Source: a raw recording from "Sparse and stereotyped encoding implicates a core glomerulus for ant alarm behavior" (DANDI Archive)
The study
The authors image odour-evoked calcium responses in the antennal lobes of living clonal raider ants (Ooceraea biroi) given alarm pheromones, general odorants or paraffin oil, to ask how alarm pheromones are represented across glomeruli and how alike this is between individuals.

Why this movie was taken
It is one of many recordings, from the bilateral imaging set; nobody chose it for what it shows, and it may be uneventful. A 91-day-old adult worker (ie1-DsRed, ObirOrco-QF2, 15xQUAS-GCaMP6s) expresses GCaMP6s in olfactory sensory neurons, whose axons end in the glomeruli; brighter means higher calcium. The alarm pheromone 4-methyl-3-hexanol (48%) is given from 2.3 to 7.3 s. Both lobes lie one above the other; right is anterior. Left panel: fluorescence. Right panel: rise over the first two volumes, black (0% or less) to white (+274%); falls are not shown, and movement or depth drift can cause speckle, patches or bright edges. Two-photon maximum projection of 8 of 33 planes (35-140 µm deep), so depth is lost; dim planes are brightened on the left. Sideways shift is corrected, bleaching is not. 40 frames about 1.2 s apart, 0 to 47.18 s; 0.77 µm per pixel.

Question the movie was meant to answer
Does calcium in either antennal lobe change around the pheromone stimulus and, if so, where, when and how similarly on the two sides?

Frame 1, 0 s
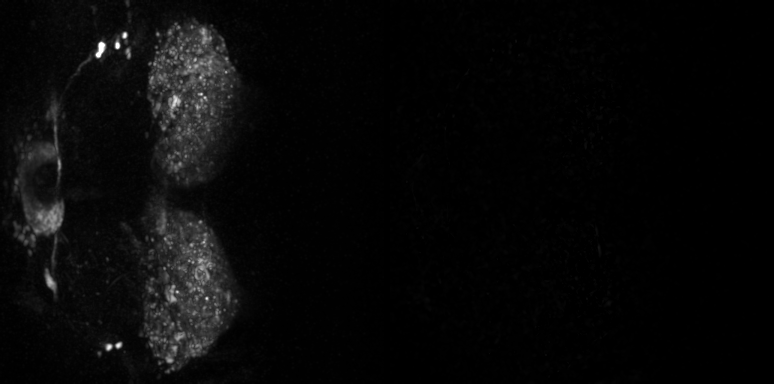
The ant's paired antennal lobes, the first smell centres in the brain, are at rest before odour arrives. Olfactory sensory neurons in each antenna detect odorants through receptors working with the co-receptor Orco, then send axons into the lobe on their own side. There the axons end in glomeruli, compact knots of synapses where, in insects generally, neurons with the same receptor converge. Spikes reaching these terminals open calcium channels, and the calcium brightens GCaMP6s while triggering transmitter release onto projection neurons and local neurons.

The experiment will ask which glomeruli the alarm pheromone 4-methyl-3-hexanol recruits, and whether left and right lobes agree. An alarm signal could use a few dedicated glomeruli or a broad combination.

Resting GCaMP6s already fills both lobes with a similar granular glow, showing labelled axons and terminals on each side, though the projection stacks glomeruli and hides many borders. Posteriorly, a thin fibre, bright lateral spots and a ring-like midline structure lie outside the lobes; they are probably other labelled cells or neuropil, which this frame cannot identify. The rise map is almost black, as expected because this volume helps define the baseline, so it says nothing yet about responsiveness.

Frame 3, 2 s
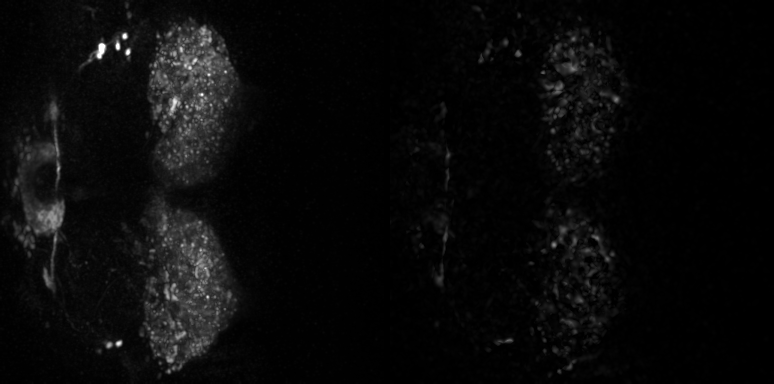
The brain has probably shifted in depth just as the odour is due, so this frame is not yet good evidence of a pheromone response. Between 1 and 2 s, both lobes gain fine speckle scattered through nearly the whole neuropil. The posterior fibre and lateral spots, which lie outside the lobes, show rises too. Part of that fibre also fades beside one group of lateral spots, while a faint strand appears near the opposite group. Calcium alone would not readily make structures swap visibility like this, but tissue moving through the imaged planes would. In a living ant, muscle contraction or haemolymph pumping could move the brain, though the cause is not visible here.

A few larger patches in one lobe, toward its lateral and posterior side, could include early calcium entry into sensory terminals. With the valve only just opening, they cannot be separated from movement. A real response should persist as compact, glomerulus-sized rises while the surrounding tissue stays quiet.

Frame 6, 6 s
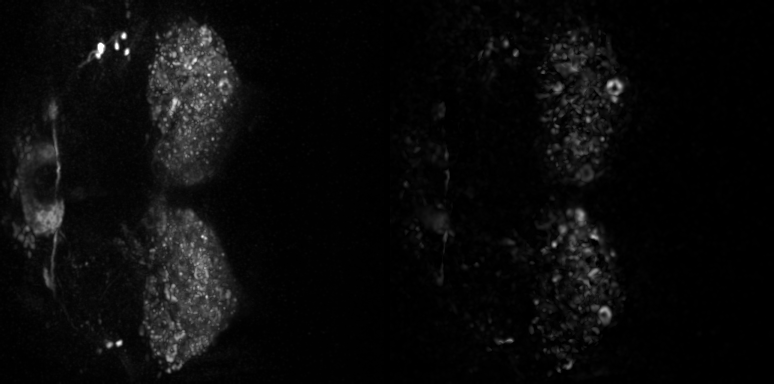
Sensory neurons tuned to the pheromone are now probably driving calcium into their terminals in a few glomeruli on both sides. A faint ring at the anterior edge of one lobe, lateral to its middle, appears at 5 s and is much brighter by 6 s. A weaker ring has emerged at a roughly mirror-image place in the other lobe. Near the midline, that second lobe's compact patch is already the clearest rise at 5 s and by 6 s is nearly as bright as the first lobe's ring, so this glomerulus is recruited at least as early. A faint ring in the first lobe forms its possible, much weaker partner.

These are the compact, growing rises expected of glomeruli, unlike the fine speckle that persists everywhere. In honeybees, axons of one sensillum class stay mainly in the outer regions of glomeruli (PMC4148592), which could explain the dark centres. The delay after valve opening probably includes odour travel and GCaMP6s rise time.

Matching positions suggest the same receptor types on both sides, but cannot prove it. The posterior lateral patches seen at 2 s have not grown similarly, so they were probably movement.

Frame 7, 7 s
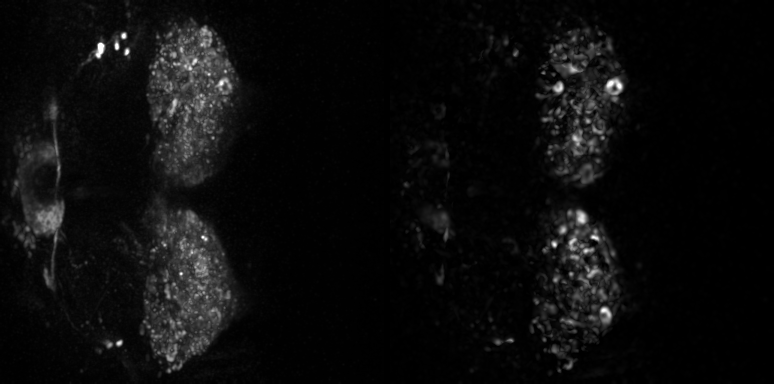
The alarm pheromone is still arriving, and calcium in the responding sensory terminals is still climbing steeply. Both mirror-image anterior glomeruli brighten by about half within this one volume, and the second lobe's patch near the midline grows by about two thirds. A rise of this kind over two seconds is expected if the receptor neurons keep firing and GCaMP6s, which decays slowly, sums their activity. The patch's possible partner in the first lobe also grows but remains a faint, blurred ring, so that pair is still uneven.

In the first lobe, a compact spot at the posterior edge, level with the anterior ring, has brightened sharply from a weak patch. It may be a later-recruited or less sensitive glomerulus, but no clear partner shows in the other lobe.

Speckle and curved streaks have also strengthened across both lobes, and the posterior fibre's rise has changed shape, so the brain has probably shifted again. That makes the new spot provisional: it needs to persist, then decline after the odour ends.

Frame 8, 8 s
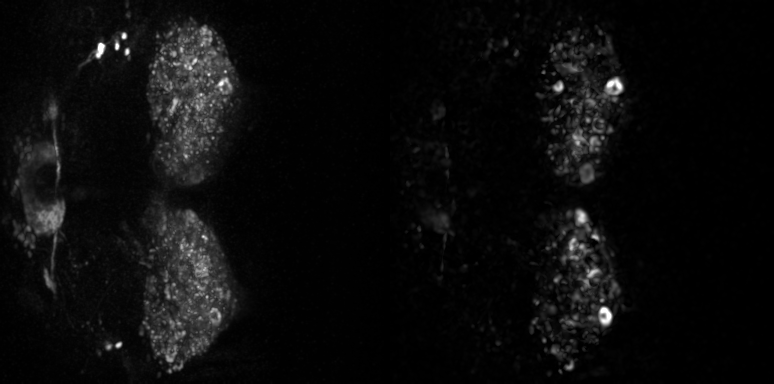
The valve has just closed, yet calcium in the responding sensory terminals is still rising or holding. The second lobe's anterior ring brightens by more than half and thickens until it stands out even in the raw fluorescence; its mirror-image partner in the first lobe strengthens a little. Residual odour probably keeps the receptor neurons firing, and GCaMP6s lags the calcium it reports, so a rise that continues just after the valve closes is expected.

Meanwhile, the speckle and streaks weaken slightly and the posterior fibre's rise shrinks, so the brain has probably moved only a little way back toward its starting depth. This view is therefore not yet a clean test of which rises are real, though compact rings stand out from the scattered speckle.

Near the midline, the first lobe's blurred ring has sharpened into a closed, glomerulus-sized outline, supporting a second pair, although its partner remains much brighter. The first lobe's posterior spot persists but is slightly dimmer and still has no clear partner, so it stays provisional.

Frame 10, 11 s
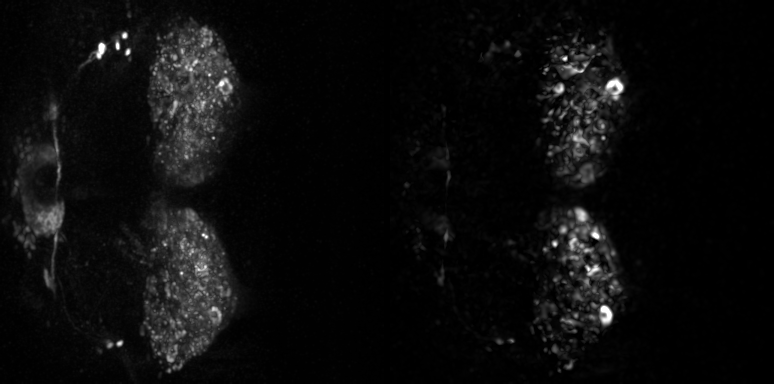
Calcium in the strongest sensory terminals is still creeping up nearly 4 s after the valve closed. The first lobe's anterior ring brightens slightly further in the raw fluorescence, reaching about three times its resting level, and the second lobe's is at least holding. GCaMP6s releases calcium at about 1 to 5 per second at 20 °C (PMC5138832), so indicator lag alone cannot readily explain this. The receptor neurons are probably still firing, driven by pheromone lingering in the air or in their sensilla, although slow calcium clearance is also possible. The brightest parts exceed the rise map's ceiling, so peak sizes cannot be read from it.

Near the midline, the second lobe's patch holds and the first lobe's ring blurs without fading, so neither has begun to recover. The brain appears to shift again between 10 and 11 s: streaks sharpen, a strand reappears beside the lateral spots, and small bright spots emerge across the second lobe. Those spots, and a sharp-edged patch in the first lobe, are therefore not convincing new responses. The first lobe's posterior spot persists, but still lacks a clear partner and remains provisional while the brain is displaced.

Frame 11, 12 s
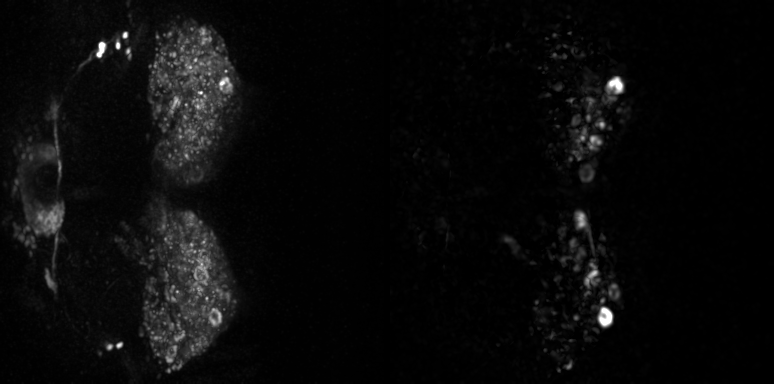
The brain has probably moved back toward its starting depth, giving a clearer view of terminals that hold peak calcium almost 5 s after the valve closed. The speckle collapses across both lobes and the posterior fibre's rise nearly vanishes with it. Both mirror-image anterior glomeruli stay intensely bright, the second lobe's now at its strongest, so their signal does not depend on displacement and is probably sustained receptor-neuron activity or slow calcium clearance.

The pair near the midline also survives: the first lobe's blurred ring resolves into a closed outline, still dimmer than its partner. Compact patches in the first lobe's medial half, a patch midway between the second lobe's two main responders, and a faint ring beside that lobe's anterior glomerulus all remain once the speckle clears, so they are candidate weaker responders.

A thin strand runs along the second lobe's anterior margin. A trace of it was already present at 1 s, before odour, so it is probably displaced tissue rather than active axons, as may be a short band beside the lobe's posterior-medial margin. The first lobe's posterior spot almost disappears with the speckle, so it was probably movement.

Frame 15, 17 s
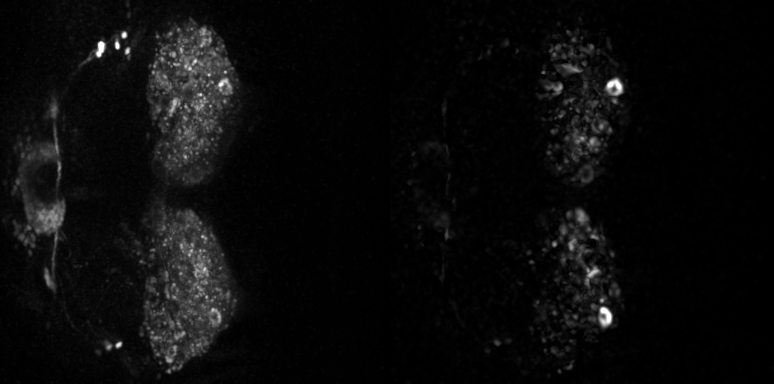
Calcium is probably beginning to clear from the most responsive sensory terminals, but slowly: about 10 s after the valve closed, the mirror-image anterior glomeruli remain the strongest on each side. Their saturated areas shrink gradually and the first lobe's dark centre reopens, while the second lobe's ring also dims in the raw fluorescence. That fits receptor-neuron firing tapering as odour leaves the sensilla, though depth drift could contribute.

The midline pair is still uneven: the second lobe's patch fades further, while its partner stays a faint ring. The first lobe's medial patches persist, dimming, through several volumes, so they are credible weaker responders. The small ring beside the second lobe's anterior glomerulus also lasts through these volumes, fading gradually rather than collapsing with the speckle, which makes it a credible weak responder too.

By 16 to 17 s, speckle, posterior-lateral patches and posterior-fibre rises return together, so the brain has probably shifted again. The anterior strand comes and goes between volumes, favouring displaced tissue over active axons.

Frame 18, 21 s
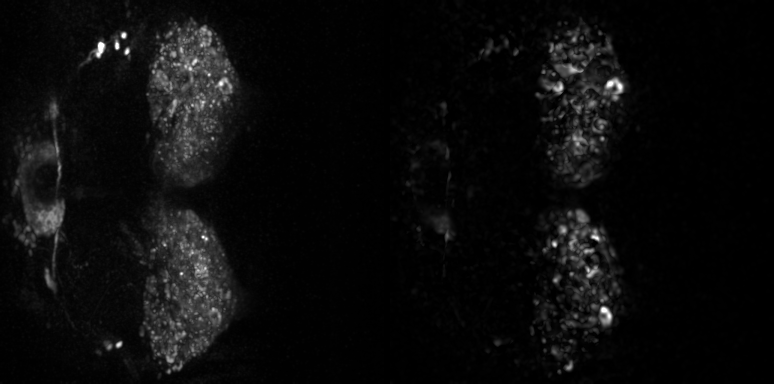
Calcium is still raised in the sensory terminals of both mirror-image anterior glomeruli about 13 s after the valve closed, but tissue movement now limits how precisely their recovery can be followed. Both shrink modestly: the first lobe's ring becomes thinner and broken, and the second lobe's ring becomes less distinct in the raw fluorescence. This fits slow calcium clearance or waning receptor-neuron firing, though displacement could produce the same changes.

The brain is probably drifting gradually in depth rather than jerking and returning. Speckle and the first lobe's posterior-lateral patches strengthen, while the posterior fibre loses its visible link to the lateral spots, as it did at 2 s. Near the midline, the first lobe's ring smears by 19 to 21 s while the second lobe's patch holds, so their difference no longer measures unequal recovery. The first lobe's medial patches persist but merge into the speckle. A spot brightening in the second lobe's medial, anterior part is sharp-edged and probably displaced tissue, not a late response.

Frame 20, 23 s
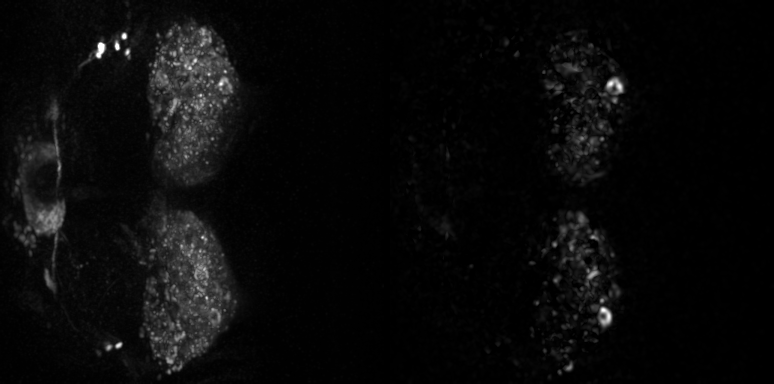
Calcium is still high but falling in the sensory terminals of both mirror-image anterior glomeruli almost 16 s after the valve closed, and a partial return of the brain toward its baseline depth now shows this more clearly. Between 22 and 23 s the speckle drops sharply in both lobes, and the first lobe's posterior-lateral patches and the posterior fibre's rise nearly vanish.

The first lobe's broken anterior ring is closed again around its dark centre, so its broken shape came from displacement. Its brightness, however, keeps declining through the closure: the saturated area is almost gone on both sides, and the ring also dims in the raw fluorescence. Slow calcium clearance or waning receptor-neuron firing therefore explains the fading better than movement does. Lingering odour could still slow that decline.

Near the midline, the second lobe's patch survives but is dimmer, while the first lobe's ring has dissolved into faint speckle, so its remaining calcium cannot be judged. The first lobe's medial patches are also weak, and the second lobe's sharp-edged spot fades with the movement, as expected for displaced tissue.

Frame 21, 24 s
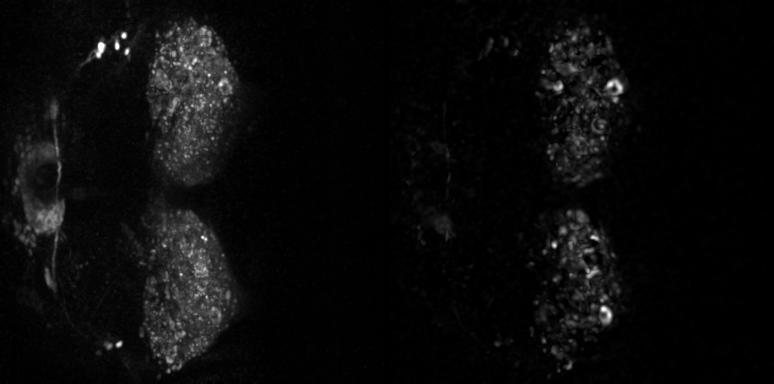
Calcium stays high in the sensory terminals of both mirror-image anterior glomeruli about 17 s after the valve closed, while the brain has probably slipped in depth again. Speckle strengthens across both lobes, and faint rises return along the posterior fibre and at the lateral spots outside them. The anterior pair barely changes, so slow clearance or continued receptor-neuron firing still fits better than rapid recovery.

The first lobe's posterior spot, much weaker a volume ago, brightens sharply together with this shift. That repeats its earlier behaviour and argues that displaced tissue, not returning odour-driven activity, produces it. Small bright spots in the second lobe's medial part strengthen too and deserve the same caution.

In the first lobe's medial half, a ring around a brighter centre shows again. It lies at one of the weaker responders seen at 12 s, a compact spot then, so the ring shape probably comes with displacement even if the glomerulus still holds some calcium. Near the midline, that lobe's own ring has not returned; only streaks lie there, and its recovery cannot be judged.

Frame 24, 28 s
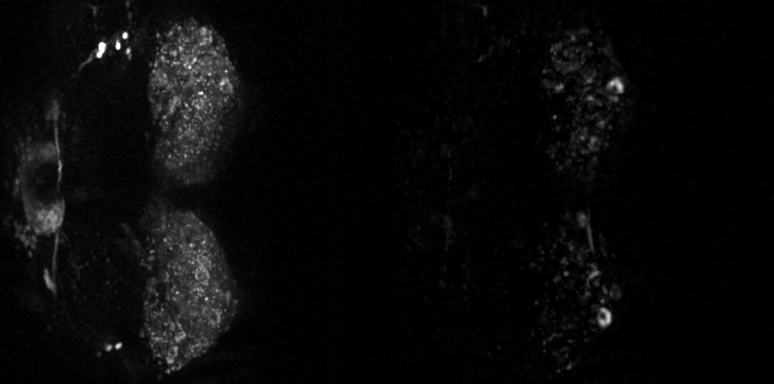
Sensory terminals in both mirror-image anterior glomeruli still hold raised calcium about 21 s after the valve closed, but their rise is now roughly half its peak. Another abrupt shift in the brain's depth separates them from most of their surroundings: speckle stays strong to 27 s, then collapses by 28 s across both lobes. The first lobe's posterior spot and the second lobe's medial spots fade with it, again as displaced tissue should. Since 24 s the anterior pair has dimmed by about a quarter in the first lobe and a fifth in the second, a gradual loss that fits slow clearance or tapering receptor-neuron firing.

Near the midline, the second lobe's patch survives weakly, while the first lobe's ring is still not visible, leaving its recovery unresolved.

The strand along the second lobe's anterior margin and the faint ring beside its anterior glomerulus reappear together, as they did at 12 s. The ring could be a weak responder, but a fine branch near the lateral spots, outside the lobe, brightens too. The brain has therefore probably not returned exactly to baseline, and the strand is not secure evidence of activity.

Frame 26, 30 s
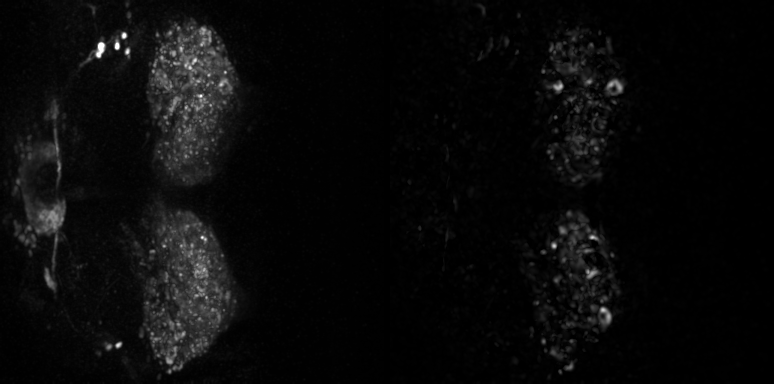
Sensory terminals in both mirror-image anterior glomeruli still hold calcium more than 22 s after the valve closed, though less than half of their peak rise now remains, while the brain first settles and then jerks in depth again. At 29 s speckle falls further, giving one of the calmest recent views. Both glomeruli stand well above their surroundings there, and the second lobe's patch near the midline shows as a compact, rounded rise, about a quarter of its peak, so that weaker responder has probably not fully recovered either. The first lobe has no equally clear partner.

By 30 s speckle and curved streaks flood both lobes, and the posterior fibre and lateral spots again show thin rises. The first lobe's posterior spot, absent at 29 s, returns with them, as do the second lobe's medial spots, repeating the pattern of displaced tissue. The second lobe's anterior ring thins while its partner's keeps a bright rim around a dark centre; because this coincides with the shift, it does not show faster recovery on one side. The midline patch is now lost in speckle.

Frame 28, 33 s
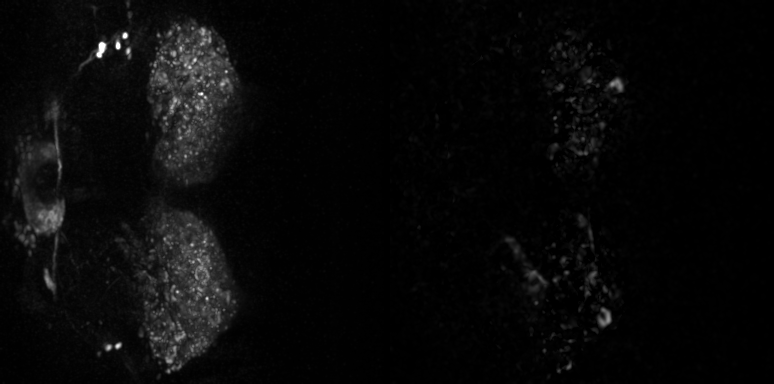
Calcium is still raised in the sensory terminals of both mirror-image anterior glomeruli more than 25 s after the valve closed, at about a third of its peak rise, though another depth shift changes how each appears. Speckle persists through 31 s, then falls sharply by 33 s. The first lobe's posterior spot and the second lobe's medial spots fade with it, again as displaced tissue should. The first lobe's anterior ring now looks smaller and less open while its partner keeps a clear dark centre, reversing the imbalance at 30 s. Such a switch fits movement better than unequal calcium clearance.

The brain has probably not returned to its starting position. A band beside the second lobe's posterior-medial margin, glimpsed as a shorter streak at 12 s, returns longer and brighter at 31 s and outlasts the speckle, with streaks strengthening there in the raw fluorescence. It could be a fibre tract or other tissue entering the imaged planes; late activity is less likely. The second lobe's midline patch reappears faintly beside the anterior strand, so its remaining calcium is uncertain.

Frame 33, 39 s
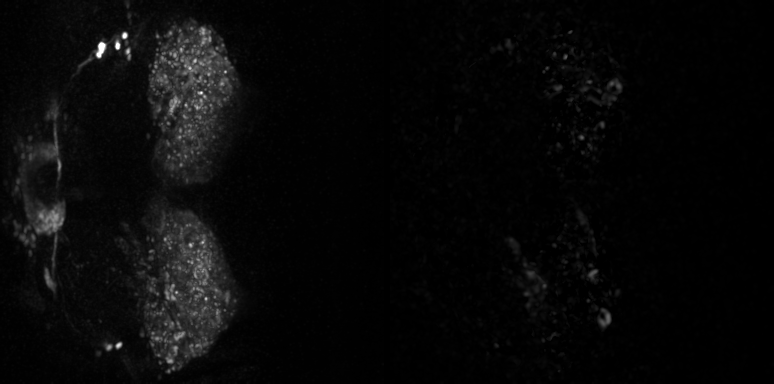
Calcium continues to fall in the sensory terminals of both mirror-image anterior glomeruli, some 30 s after the valve closed. Both rings fade gradually through 36 s, then drop further by 38 s and remain faint at 39 s, at about a fifth of their peak rise, with dark centres still visible. Speckle drops too, but both glomeruli are about half as bright in the calm 38 s view as they were in the calm view at 29 s, so this matched dimming fits tapering receptor-neuron firing or calcium clearance. Depth displacement and bleaching, which has dimmed the lobes by roughly a tenth, could still contribute, and neither side has clearly recovered first.

The brain jerks briefly at 36 s: speckle floods both lobes, the first lobe's posterior spot returns, and patches flare near the midline in the second lobe. These largely subside by 38 s, as displaced tissue should, leaving that lobe's midline responder unresolved. The posterior-medial band and anterior strand persist but weaken, so the baseline depth is probably still not fully restored. The small spot beside the second lobe's anterior glomerulus outlasts the jerk and remains a possible weak responder.

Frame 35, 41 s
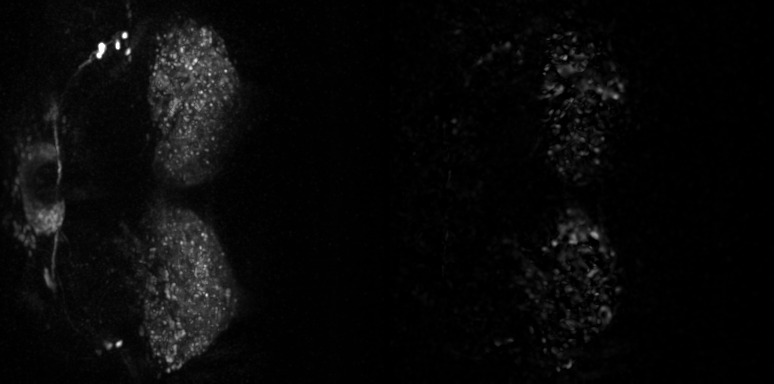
Another shift in the brain's depth is probably interrupting the view just as calcium seemed to be clearing from the responding sensory terminals. From 39 to 41 s speckle builds across both lobes, and by 41 s the lateral spots and posterior fibre outside them show rises too. The first lobe's posterior spot and lateral patches return, while patches brighten in the second lobe's medial, anterior part. More than 30 s after the valve closed, this scattered pattern is unlikely to be renewed odour-driven firing.

The second lobe's anterior glomerulus keeps a dim ring around a dark centre, so its terminals may still hold some calcium. Its partner breaks into irregular patches, but because this comes with the shift, it does not show faster recovery on that side.

The second lobe's anterior strand and posterior-medial band fade as the speckle rises, strengthening the view that both were tissue moving through the imaged planes rather than late activity.

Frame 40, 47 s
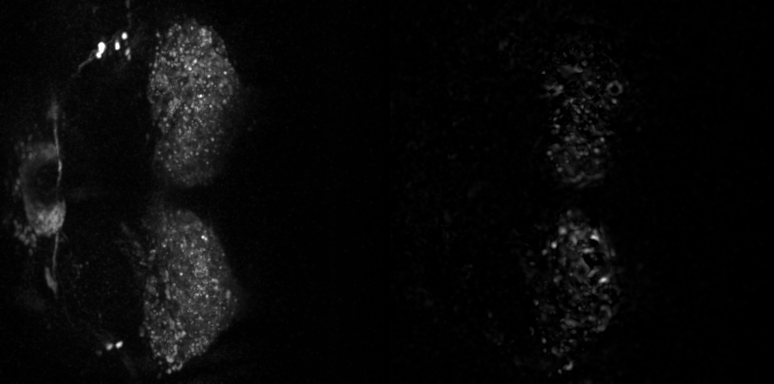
Sensory terminals in the first lobe's anterior glomerulus probably still hold some calcium almost 40 s after the valve closed: its broken patches reform into a closed ring by 46 to 47 s, far dimmer than at its peak but still above rest in the raw fluorescence. The 41 s break-up was therefore mostly displacement. The second lobe's ring persists through 46 s, then blurs, and no longer exceeds rest in the raw fluorescence, but this depends on depth, so final recovery cannot be compared fairly between sides.

The brain has probably settled at another depth. Rises at the posterior fibre and lateral spots fade, yet the fibre again loses its visible link to one group of spots. In the second lobe's medial, anterior part, a dark area edged by sharp bright patches returns from 45 s, as in the displaced views at 21 and 30 s; displaced tissue is likelier than late inhibition, especially as falls are not shown.

Overall, the pheromone response is best supported in one mirror-image anterior pair, rising during odour, peaking about 4 to 5 s after the valve closed and halving by about 28 s. The midline pair is weaker and uneven, and weaker medial glomeruli probably respond in both lobes. This bilateral match suggests, but cannot prove, shared receptor types.

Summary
Olfactory sensory neurons turn odorant binding at Orco-containing receptors into spikes. Calcium entering their axon terminals triggers transmitter release and brightens GCaMP6s inside glomeruli. At rest (0 s) both lobes glowed diffusely. At 2 s fine speckle appeared, including in tissue outside the lobes, so the brain had probably moved. From 5 to 6 s, during the pheromone, a compact ring rose at the anterior edge of each lobe, lateral to its middle. Both kept rising after the valve closed and peaked at about 11 to 12 s. A midline pair rose as early, unevenly: the second lobe's patch was strong, its partner faint. The anterior pair then declined steadily, to about half by 28 s and a fifth by 39 s, leaving a faint ring in the first lobe at 47 s. Lingering odour, continued firing or slow calcium clearance could explain this persistence. Repeated depth shifts, as at 21 and 30 s, raised speckle elsewhere; the first lobe's posterior spot came and went with them.

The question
Largely answered. Calcium rises in both antennal lobes after pheromone onset, most clearly in one mirror-image anterior glomerulus per side. The calmer volumes at 12 and 29 s show the pair outlasting the movement, and a repeat presentation in this ant shows the same pair with a similar slow decline. Position and onset match to within about one volume, and both reach half their peak rise at nearly the same time; peak sizes cannot be compared because the map saturates. The midline pair is real, since it also recurs in the repeat. Weaker medial glomeruli in both lobes, and a small ring beside the second lobe's anterior glomerulus, survive the calm volumes at 12 to 14 s and recur there too, so they probably respond; the posterior spot does not recur. A paraffin oil recording from this ant, differently aligned, shows speckle but no such anterior pair. This argues against an air-puff or solvent effect, though not for selectivity over other odorants. Late recovery cannot be compared between sides because of depth shifts and mild bleaching.

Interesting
1. The anterior responders have dark centres (8, 30 and 47 s). Sensory terminals may occupy an outer shell, as stained axons do in honeybee glomeruli (PMC4148592), leaving the core to other neurites. Moderately sure, since a projection can distort this. Single-plane imaging with a synaptic marker and labelled projection neurons would test it.

2. The response long outlasts the 5 s odour. GCaMP6s unbinds at about 1 to 5 per second at 20 °C (PMC5138832), too fast to explain a halving that takes about 16 s after the peak. In flies, sensory axons can also keep raised calcium after odour ends (PMC5960692). Measuring the odour at the antenna and recording sensillum spikes would separate lingering pheromone from slow clearance.

3. The second lobe's medial, anterior part contains a dark area edged by bright patches, seen at 21, 30 and 47 s. It comes with displaced views, so movement is likelier than inhibition. Signed traces with three-dimensional registration would settle it.

4. A posterior fibre, lateral spots and a ring-like midline structure are labelled outside the lobes. They could be Orco-expressing axons, driver leak or signal unrelated to GCaMP6s. Their rises are mostly movement. GCaMP and Orco staining, plus animals lacking the driver, would identify them.

